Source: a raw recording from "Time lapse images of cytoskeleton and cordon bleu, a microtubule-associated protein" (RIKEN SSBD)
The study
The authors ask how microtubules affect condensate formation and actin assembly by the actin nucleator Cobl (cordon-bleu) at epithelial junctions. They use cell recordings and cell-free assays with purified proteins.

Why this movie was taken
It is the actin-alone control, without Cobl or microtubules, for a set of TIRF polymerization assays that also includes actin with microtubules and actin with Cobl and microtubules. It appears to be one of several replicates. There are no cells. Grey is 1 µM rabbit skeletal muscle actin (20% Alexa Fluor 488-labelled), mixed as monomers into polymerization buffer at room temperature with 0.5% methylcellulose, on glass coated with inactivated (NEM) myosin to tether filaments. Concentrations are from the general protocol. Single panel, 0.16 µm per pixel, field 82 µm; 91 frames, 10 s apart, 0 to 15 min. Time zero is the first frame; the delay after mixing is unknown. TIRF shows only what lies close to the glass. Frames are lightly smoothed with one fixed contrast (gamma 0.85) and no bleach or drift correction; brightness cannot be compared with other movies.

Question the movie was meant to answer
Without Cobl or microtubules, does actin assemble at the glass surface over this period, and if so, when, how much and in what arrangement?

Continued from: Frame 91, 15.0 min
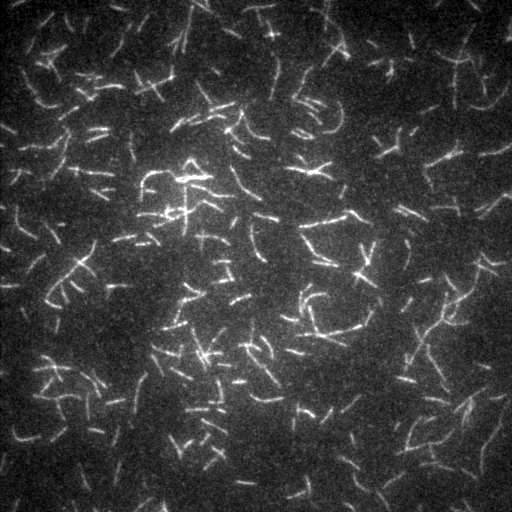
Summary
Purified actin assembles here without a nucleation factor. From other work, small nuclei are unstable, and surviving ones elongate mainly at their barbed ends. This movie shows mostly diffuse actin at 0 min, about two short filaments by 1.2 min and seven or eight at 3.2 min. Filament number rises most steeply at about 6–10 min, passing 100 near 9 min, then more slowly to about 140 at 11.2 min and 180–220 at 15 min. Total filament length does not slow: it roughly triples from 9 to 15 min, to about 1 mm. These are estimates; overlap hides some filaments.

Many filaments appear already 1–3 µm long, so they probably formed in solution and were then captured by methylcellulose crowding and inactivated myosin. Typical lengths rise from 1–2 µm to 2–5 µm, because most held filaments grow slowly, at 0.2–0.4 µm per minute, and because some join. From about 9 min, contacts increasingly shape the arrangement: filaments pivot, abut, pack side by side and separate. Most V, Y and forked shapes assemble from separate rods, change angle or come apart, so they are probably contacts rather than branches.

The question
Yes: actin accumulates at the glass without Cobl or microtubules. A few filaments are visible from 0.2 min, and the clear rise begins after about 4 min. By 15 min there are roughly 200 in the field, about 30 per 1,000 µm². They are scattered and randomly oriented, with loose clusters and occasional lines over 10 µm, but no nucleation focus or convincing branching. Frames at 0, 3.2, 11.2 and 15 min show this best.

The movie answers clearly for timing and arrangement, but only partly for amount. TIRF misses polymer in solution, capture cannot be separated from local nucleation, and mixing time is unknown. The two replicate controls also fill gradually, but final number varies about twofold, so this field alone cannot set the baseline or measure Cobl's effect.

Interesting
1. Held filaments elongate steadily but slowly. The upper-right one keeps one end fixed while the other advances from 2.2 to 15 min, taking it from 2.7 to 6.9 µm. That is about 0.3 µm per minute, or two subunits per second, against roughly 1.6 µm per minute expected at 1 µM (PMC4375888). Of 45 well-isolated held filaments, about 70% lengthened and about a quarter did not, as if some growing ends were blocked; the replicates also contain both kinds. Less active monomer or partial end-blocking could explain the low rate. Continued late growth argues against monomer exhaustion. Confidence is high for the growth, low for its cause. Gel-filtered actin and two-colour seeds, with pelleting to measure polymer, would test it.

2. Some filaments may anneal. At the top, two rods of about 4 µm meet at 8.2 min and by 8.7 min form one line of 8–9 µm that later flexes as a single arc of 10–11 µm until the end. Near-touching rods also become smooth lines of about 6–7 µm near the left cluster at 11.5 min and right of centre at 14.2 min. Confidence is moderate, since other lines split within 10 seconds. Mixing differently labelled, stabilized filaments without monomer, at one frame per second, would distinguish joining from abutment.

3. Filaments gather repeatedly at certain sites and pack reversibly without an added crosslinker. The left cluster persists, whereas the wedge right of centre opens within 10 seconds. Patchy myosin and methylcellulose depletion are probable causes; methylcellulose above about 0.2% bundles dense actin by itself (PMC2443286). Confidence is moderate. Labelling the myosin and varying methylcellulose would test both, and would show whether such clusters could mimic Cobl-dependent foci.

